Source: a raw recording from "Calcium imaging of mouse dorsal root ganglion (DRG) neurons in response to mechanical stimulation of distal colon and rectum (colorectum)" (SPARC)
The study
The authors image whole mouse dorsal root ganglia (T12 to S1), ex vivo and still connected to the colorectum, to characterise how colorectal sensory neurons respond to mechanical and chemical stimuli and where those neurons lie.

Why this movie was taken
It is one of many recordings made across ganglia, mice and stimuli, not chosen for what it shows. It is the S1 ganglion of a 23-week male, zymosan group (treatment not explained); "Lyr1" probably means one focal layer. The stimulus, read from the file name, is mucosal shear (fluid flow along the colorectal lining); its onset is not recorded. VGLUT2 neurons express GCaMP6f, brighter when calcium rises; widefield. Few of a ganglion's neurons serve the colon. Top: fluorescence as deposited, reduced in size. Bottom: same field, aligned and lightly smoothed, showing local rise over baseline relative to surroundings (white 4%); it hides field-wide changes, and movement, focus shifts, debris or dust can light it up. 175 frames, one in 12 kept, about 0.2 s apart over about 35 s (timed from this mouse's other recordings); brief events can be missed. Scale unknown.

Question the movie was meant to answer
Do any neurons in this ganglion change calcium during mucosal shear, and if so which and when?

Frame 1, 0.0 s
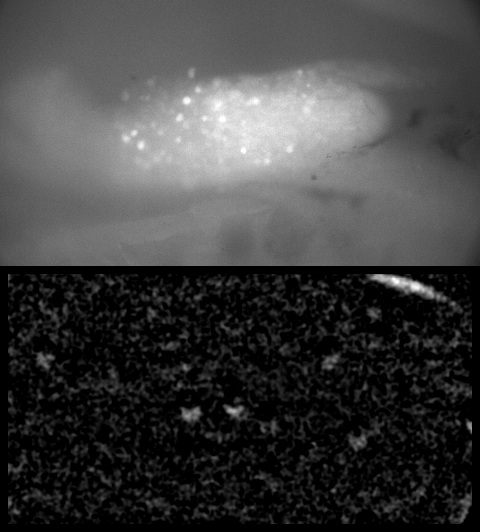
This S1 dorsal root ganglion holds the cell bodies of sensory neurons whose single axon splits, one branch to peripheral targets and the other to the spinal cord; a few serve the colorectum through the pelvic nerve. Shear along the mucosa should deform their endings, either opening mechanosensitive channels directly or acting through signals from the epithelium. In sensory neurons generally, the resulting spikes travel toward the cord and can invade the soma, where voltage-gated channels admit calcium. GCaMP6f then brightens. In this kind of preparation it separates single spikes up to about 4 Hz and merges faster ones into a raised level [PMC6513768], so one spike's signal fades within a fraction of a second. Zymosan may have altered excitability, but one recording cannot show that.

The ganglion now looks at rest, with no convincing neuronal response. Scattered round somata stand out over a hazy glow from out-of-focus cells and fibres. Their steady brightness probably reflects differences in GCaMP6f expression, resting calcium and depth, so the brightest cells need not be active. In the change map these somata are mostly silent. Its faint patches lie both within the ganglion and beyond it, and do not clearly match somata, while the strongest streak lies in tissue outside, favouring movement or dust over calcium. Whether shear has begun is unknown.

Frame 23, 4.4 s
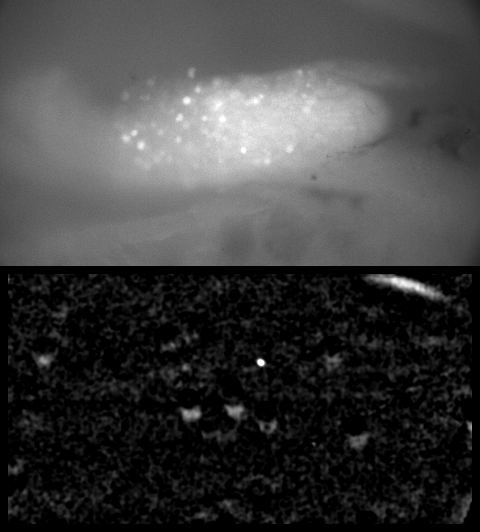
One neuron about midway along the ganglion, near its upper margin, has switched from quiet to active. Its small round soma, dim at rest beside a brighter neighbour, shows nothing at 0.8 s, begins to gain calcium at about 1.2 s, and by 2.2 s stands about 8% brighter than at rest relative to its surroundings. It levels off near 9-10% from about 2.6 to 4.4 s, when it can be picked out in the raw fluorescence. Because a single spike's GCaMP6f signal would have faded long before, the cell is probably firing repeatedly, with calcium entry and removal now about balanced. The change map saturates at 4%, so the plateau shows only in the fluorescence itself.

The neighbouring somata stay silent and the ganglion has not moved, which rules out displacement as the cause and suits a ganglion where few cells serve the colon. Shear-driven firing is plausible, but without a known onset, spontaneous activity remains possible. The fainter patches and the outer streak persist in place without following somata, supporting the earlier view that they are not neuronal.

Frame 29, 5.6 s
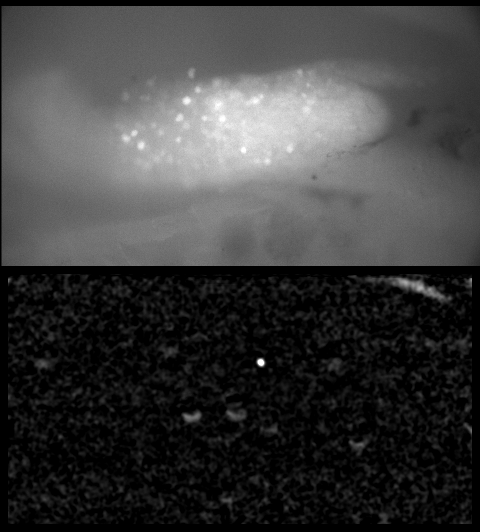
The same neuron keeps its calcium high, and no other soma joins it, as the ganglion itself begins to move. The cell holds about 9-10% above rest to 4.8 s and then slips to roughly 8% by 5.6 s. Its strong signal has now lasted more than three seconds, which favours continued firing, with calcium entering nearly as fast as pumps and exchangers remove it.

From 5.4 s the tissue shifts under the lens, by about one soma width at 5.6 s. The deposited images were evidently stabilised on the cells, because the somata stay put while blank edges open. In this mouse's distension recording the tissue shifts in four sustained steps of about five seconds, much like the pressure steps used in earlier work with this preparation [PMC6513768], so loading the colorectum probably tugs the ganglion. The shift here may therefore mark the start of flow. If so, the neuron began firing about four seconds too early to be answering it, unless flow started before it moved the tissue.

The faint patches and the outer streak weaken together as the tissue shifts, which supports dust over calcium. The neuron's compact signal persists through the shift.

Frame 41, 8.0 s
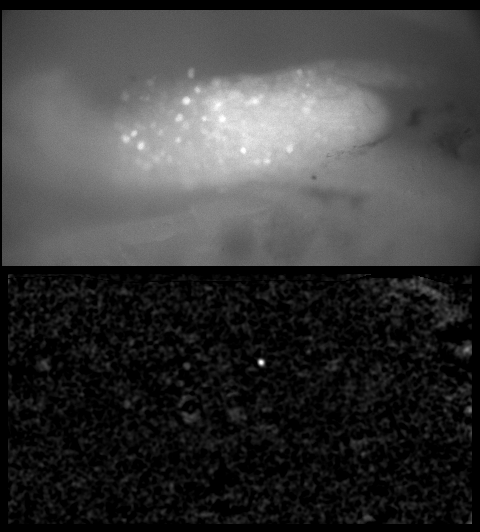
The active neuron's calcium falls, with one partial rebound. Its signal is still about 8-9% above rest at 5.8-6.0 s, drops to about 3% by 7.2 s, jumps back to about 6% at 7.4 s and settles near 5% at 8.0 s. The soma now stands out less beside its brighter neighbour.

Calcium removal by pumps, exchangers and mitochondria now outpaces entry, as expected if firing has slowed. The quick rebound is better explained by a few more spikes than by clearance alone. It is unlikely to be movement, because bright neighbouring somata change contrast by only a few per cent, far less than this cell. Adaptation of a stimulated ending or the waning of a spontaneous burst could both explain the decline.

The tissue keeps swinging back and forth by about one soma width between frames. No second neuron clearly responds. Very faint marks on two bright somata at 8.0 s coincide with a large swing, as the outer streak and patches nearly vanish, so misalignment is likelier than calcium.

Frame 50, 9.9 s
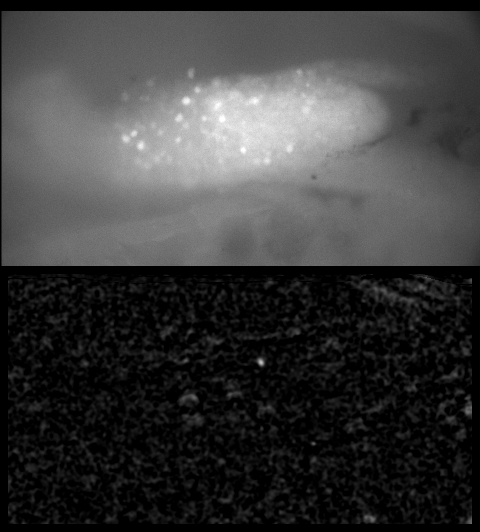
The active neuron has a second, smaller calcium rise before heading toward rest. Its signal climbs from about 4% at 8.2 s to almost 7% at 8.8-9.0 s, then falls to about 4.5-5% by 9.5-9.7 s and below 3% at 9.9 s, more than seven seconds after it first became strong. The most likely reading is a renewed bout of spikes that then slowed or stopped, letting calcium clearance outrun entry. A calcium load from one early burst that was merely clearing slowly would not rise again.

The tissue continues to swing under the lens, and the map's spot grows and shrinks partly in step. Movement is an unlikely cause of the rise, because the contrast of other somata stays within a few per cent over the same frames. The last value, at 9.9 s, coincides with a large swing, but that is again too small an effect to account for the fall. No second neuron joins; the paired crescents swap sides together as the tissue moves, which points to dust.

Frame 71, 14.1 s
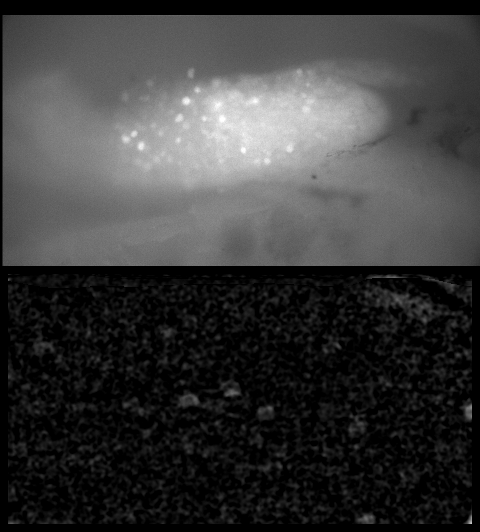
The active neuron has returned to rest, ending a calcium elevation of roughly ten seconds. It is still about 3% above rest at 10.3-10.5 s, 1-2% from 10.9 to 11.3 s, and lost in background from about 12.3 s. Firing has probably stopped or become too sparse to detect, letting pumps, exchangers and mitochondria clear somatic calcium while GCaMP6f releases its own. It stays at rest in sharp frames up to 14.1 s, so movement does not explain the loss, and the full recovery argues against a lasting focus change or damage. An adapting ending or the close of a spontaneous burst both remain possible.

The ganglion is meanwhile jolted. At 12.9 s somata and the ganglion's edge smear together, with milder blur at 10.1 and 11.9 s, and the map lights thin edge lines rather than round cells. The cells are sharp again by 13.1 s and none fills in afterwards, so the jolt recruits no neuron detectably. The tissue is still swinging back and forth, so the blurred frames were probably caught in mid-swing.

No other neuron responds: the remaining arcs and patches change shape as the tissue moves, without tracing somata, as dust would.

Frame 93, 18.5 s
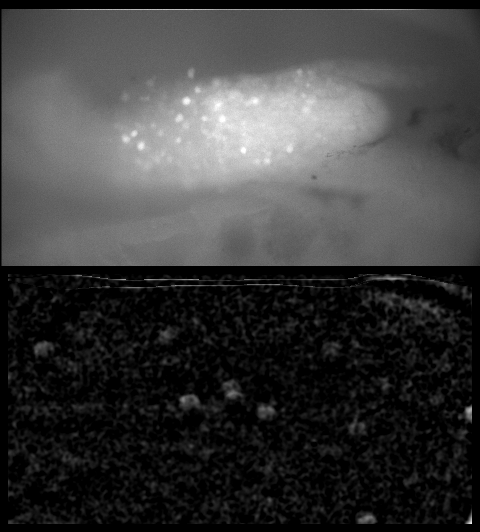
The neurons stay quiet while the ganglion is rocked steadily. The cell that was active earlier shows no new calcium rise from 14.1 to 18.5 s, so it has now been near rest for more than six seconds, and no other soma clearly responds. So far its activity is a single prolonged episode, with a small second rise, rather than a burst repeating every few seconds.

The tissue swings by about one soma width in a regular rhythm, apparently about twice a second, although true pulses could be faster because most frames were dropped. Such regularity suits a pump driving fluid along the colorectum better than irregular gut contraction, so flow is probably still running. If it is, the silence means that no detectable soma here is following it, or that the one responder has adapted. Silence at the soma does not prove that the axon is silent, because isolated spikes may admit too little calcium to detect in widefield, and brief events could fall between the kept frames.

The faint patches strengthen together at their old positions by 18.5 s, including outside the ganglion, and do not match somata, which again fits dust.

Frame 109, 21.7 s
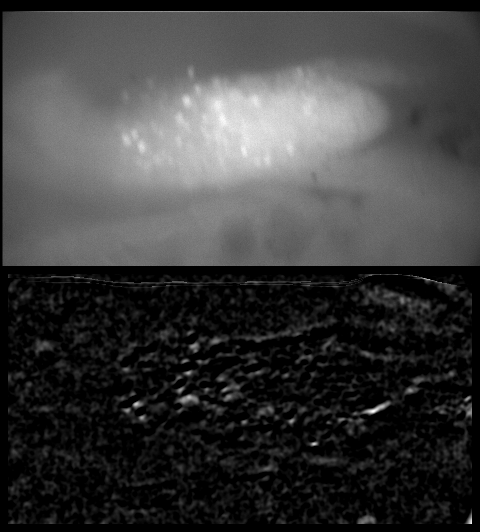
The neurons stay quiet from 18.5 to 21.1 s: the previously active cell shows no new calcium rise, leaving it near rest for about nine seconds, and no other soma responds. The rhythmic rocking of the tissue continues without recruiting them.

At 21.7 s the ganglion is jolted more strongly than at 12.9 s, rather than broadly activated. Somata of every brightness smear in the same steep direction, and the ganglion's edge and the dark debris beside it blur too. The bright slivers in the map follow these edges, whereas recruited neurons would fill in as round somata. The smear runs along the same axis as the rocking, so this frame probably caught the tissue in mid-swing. Pulsing flow tugging on the attached colorectum is a likely source, though muscle contraction or a disturbance of the bath or stage remains possible. A small calcium rise could be hidden in this frame. The persistent faint patches do not smear with the cells, which strengthens the case for dust in the optics.

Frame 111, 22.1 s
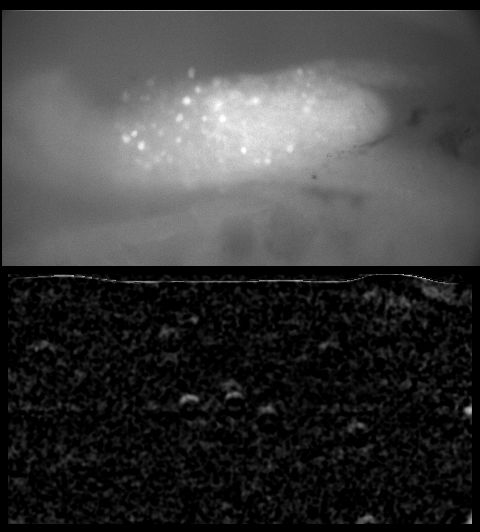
The ganglion is sharp again after its jolt, and no neuron shows a calcium response to it. The somata are round by 21.9 s, and the remaining slivers along the ganglion's edge and debris fade by 22.1 s, although the tissue continues its rhythmic rocking. This supports tissue displacement rather than broad activation: this ganglion's own active cell took seconds to lose its signal after sustained firing, so strongly driven somata should still glow now.

That also makes it less likely that the blurred frame hid a large response, although a few spikes could have gone undetected and a delayed rise could still follow. The neuron that was active earlier stays near rest, so the jolt has not visibly restarted its firing. The three crescents that remain, paired with dark arcs, do not outline somata and again fit dust. The quick recovery does not by itself reveal whether gut, fluid or stage moved the tissue.

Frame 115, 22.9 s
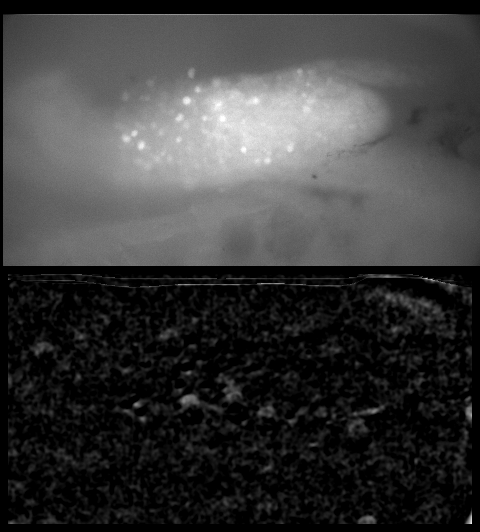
The neurons remain quiet while the ganglion keeps moving. By 22.9 s, more than a second after the jolt, no soma shows a convincing calcium rise, so the delayed response left open earlier has not appeared. The previously active cell also stays near rest. This suggests the jolt did not drive strong firing, although sparse spikes could still go undetected.

At 22.9 s thin slivers return along the ganglion's debris-lined lower edge and beside a pair of bright somata, after being absent from 22.3 to 22.7 s. They follow edges without filling round cell bodies, while the somata in this frame stay sharp. Because the map blends neighbouring moments, another jolt probably falls very close to this frame; its size cannot be judged here. It fits the continuing rhythmic rocking, which probably reflects pulsing flow in the colorectum.

The weak central patch changes from crescents to a slanted smudge as the tissue shifts at 22.5 s, which again suits dust better than calcium.

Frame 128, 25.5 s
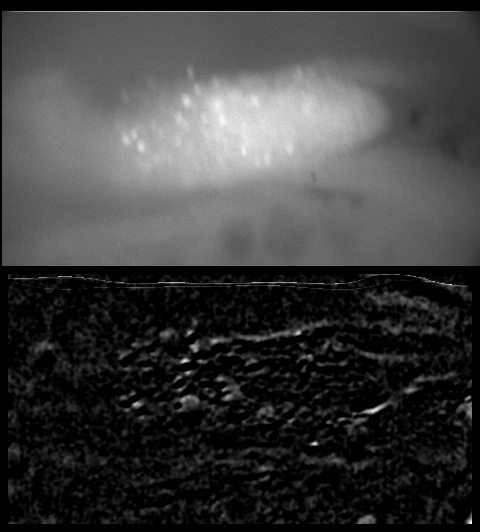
The ganglion is jolted again, twice, and its neurons still show no convincing calcium response. The slivers at 22.9 s belong to a displacement at 23.1 s, when somata and edges smear about as strongly as at 21.7 s; a weaker blur follows at 23.5 s and the slivers vanish by 23.7 s. From 23.7 to 25.1 s the somata are sharp and quiet, including the cell that was active before, now near rest for about 13 seconds. That movement therefore evoked no detectable somatic calcium rise.

At 25.5 s somata of all brightnesses, the ganglion's edge and the nearby dark debris smear along one steep axis. The map again lights edges and streaks rather than round cell bodies, so this is another jolt, not recruitment. Although the smeared frames come at uneven intervals, they lie along the axis of the regular rocking, so they are probably swings caught in motion rather than separate contractions. A small response could be hidden in this frame; a strong one should outlast the blur.

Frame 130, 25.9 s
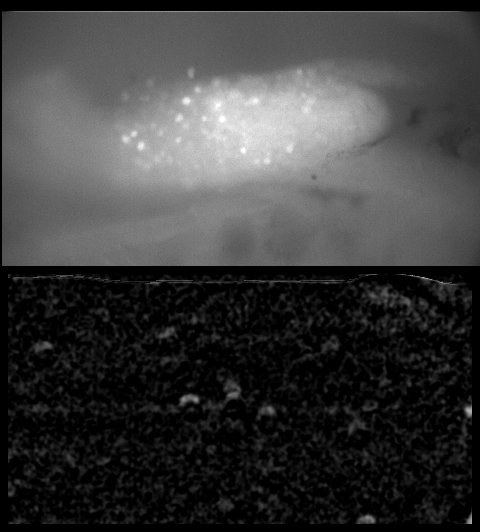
The ganglion is sharp again after its latest jolt, and no neuron shows a calcium response so far. Somata and the debris along the ganglion's edge are crisp by 25.7 s. The map's edge slivers are weaker then and gone by 25.9 s; their lag behind the already sharp cells probably comes from smoothing across frames. No round soma fills in as they clear, including the cell active earlier, now near rest for almost 14 seconds.

A strong burst during the blur should still be glowing after only 0.4 s, so this jolt probably did not recruit many neurons, though sparse spikes or a delayed rise remain possible. The tissue has not come to rest: it still swings by about one soma width between frames, so the jolt is probably one phase of the continuing rocking. The remaining crescents, each with a dark partner, again fit dust rather than calcium.

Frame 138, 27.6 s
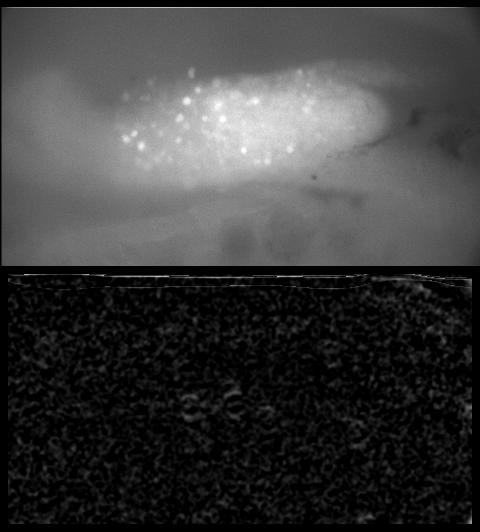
The neurons stay quiet from 25.9 to 27.6 s, and the delayed response to the latest jolt that I left open has not appeared. Two seconds after that displacement, no round soma has filled in. The cell that was active earlier shows no new calcium rise and has now been near rest for more than 15 seconds. The somata stay sharp apart from slight blur at 27.4 s, so a response is unlikely to be hidden. None of the jolts has therefore evoked detectable somatic calcium, which suggests that such brief tugs did not drive strong firing here, though isolated spikes could be missed.

The tissue keeps rocking, with a large excursion at 27.4 s that swings back by 27.6 s. The faint patches hold steady to 27.4 s, then weaken together, inside and outside the ganglion, with that swing. Separate neurons would hardly fall silent in the same 0.2 s, so this again fits dust.

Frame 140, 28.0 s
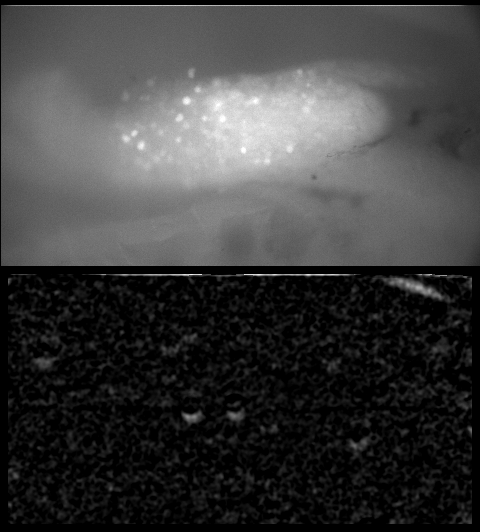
The rocking of the ganglion stops, and the neurons remain at rest. By 27.8-28.0 s the tissue no longer swings between frames and lies close to its starting position, after about 22 seconds of rhythmic movement. If the movement was the pull of flow along the colorectum, flow has probably just ended. No round soma shows a calcium rise from 27.6 to 28.0 s, so its end has not yet evoked an off-response, and the cell that fired earlier has been quiet for almost 16 seconds. That cell's single long episode therefore lies mostly before and early in the rocking, with nothing later.

The patches that weakened at 27.6 s return together by 27.8 s, inside and outside the ganglion, along with the outer streak, as the tissue moves back toward where it began. Separate neurons would be unlikely to fall silent and recover in step, and tissue beyond the ganglion has no reason to join them, so the return further favours dust over recruitment. The somata stay round and sharp, so a strong response is unlikely to be hidden, though sparse spikes could be.

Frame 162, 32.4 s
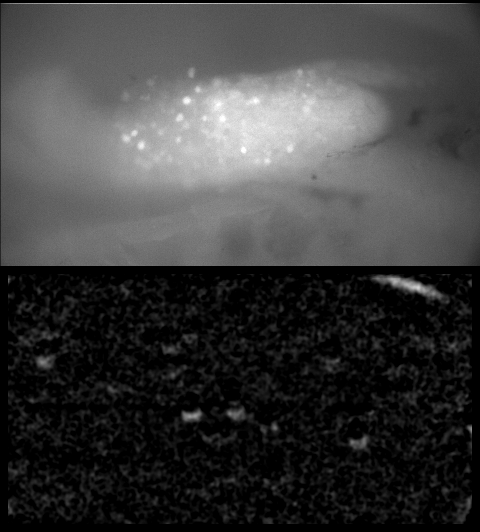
The neurons remain quiet from 28.0 to 32.4 s, with the ganglion now still. No round soma shows a convincing calcium rise, and the cell that was active earlier has now been near rest for about 20 seconds. That silence, twice as long as its episode, makes regular repetition on this timescale less likely. If flow ended when the rocking stopped, no neuron here gives a detectable off-response within the next four seconds, though sparse spikes could go undetected. The somata and the ganglion's edge stay sharp, so no further jolt is seen and none of the earlier ones has been followed by late recruitment.

The patches inside and outside the ganglion hold their places while the outer streak strengthens slightly, as the tissue drifts a little further toward its starting position. A small mark near the ganglion's lower margin looks more compact at 32.4 s, but its change is no larger than the surrounding flicker, so it is not evidence of a second responding neuron.

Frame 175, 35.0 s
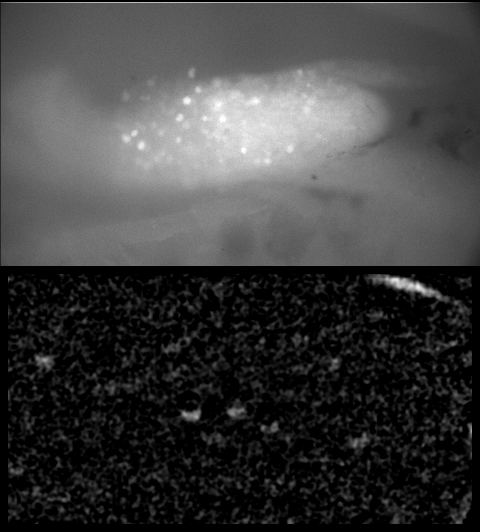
The recording ends with the neurons still at rest: no round soma shows a convincing calcium rise from 32.4 to 35.0 s, and the cell that was active earlier has now been quiet for almost 23 seconds. The small mark near the ganglion's lower margin neither grows nor fills a soma, so it remains unconvincing as a second responder. The other patches and the outer streak stay in place, as dust would. The grainier map at 35.0 s is probably weaker smoothing at the end of the recording, not scattered neuronal activity.

Over the whole movie, one neuron changed calcium convincingly, rising from about 1.2 s, reaching about 10% and recovering by about 12 s. Its long episode, with a second smaller rise near 9 s, suggests sustained firing. The rise preceded the rhythmic rocking of the tissue, from 5.4 to about 27.5 s, by roughly four seconds. If that rocking marks the flow, shear probably did not start the response, and spontaneous firing becomes the better guess; without a recorded onset this stays an inference. Weak or brief responses elsewhere could have been missed.

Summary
This S1 ganglion houses sensory neurons whose peripheral endings, in a few cases, lie in the colorectum. Spikes from those endings can invade the soma, where calcium enters through voltage-gated channels and brightens GCaMP6f; pumps, exchangers and mitochondria then clear it. At 0.0 s no neuron was convincingly active. One small neuron, midway along the ganglion near its upper margin, began to gain calcium at about 1.2 s and held about 9-10% above rest from 2.6 to 4.8 s. It fell after 6 s, rose again to almost 7% near 9 s, and was lost in background by about 12.3 s. That course suggests repeated firing that slowed, briefly resumed and stopped. The cell stayed near rest until 35.0 s, and no other soma convincingly joined it. From 5.4 to about 27.5 s the tissue was displaced and rocked rhythmically, apparently about twice a second, with jolts blurring the cells at 12.9, 21.7, 23.1 and 25.5 s. None was followed by a detectable calcium response.

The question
The movie answers this partly. Yes, one neuron changes calcium, from about 1.2 s until about 12 s; it remains quiet at 14.1, 22.1, 28.0 and 35.0 s. The other patches do not follow somata and change as the tissue shifts, so they are probably dust or movement. Shear probably did not start the response. The onset is not recorded, but the rocking probably reflects flow: another shear recording of this mouse shows a similar rhythm over nearly the same period, whereas its distension recording shows four sustained shifts of about five seconds without that rhythm. The neuron began about four seconds before the rocking and was silent for most of it. Flow that began before moving the tissue, or a disturbance while starting it, cannot be excluded. Weak, brief or deep responses elsewhere could be missed.

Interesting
1. The neuron may fire spontaneously. In this mouse's distension recording the same cell brightens once, with the first step, but not with three later ones, which displace the tissue more; in the other shear recording it is silent during the rocking and seems to brighten only in the last two frames. I am confident of the long bouts, less so of their cause: a strongly adapting colorectal ending could also answer one step. Long recordings without stimulation, repeated time-stamped shear and distension, and block of the pelvic nerve would separate these.

2. The responder was dim at rest, while brighter somata showed no convincing change. Resting brightness therefore did not predict activity, perhaps because it reflects expression or depth. I am confident of this for one cell only. Ratiometric or two-photon imaging, with colorectal retrograde tracing, would test it and show whether the silent cells serve the colon.

3. About 22 seconds of rocking evoked no detectable new calcium response, so moving the ganglion may be a poor stimulus for these cells, and few of them may answer this flow. I am moderately confident that strong firing was absent, but the pump as source is inferred. Recording pump and pressure with the images, and varying the pulse rate, would test it.

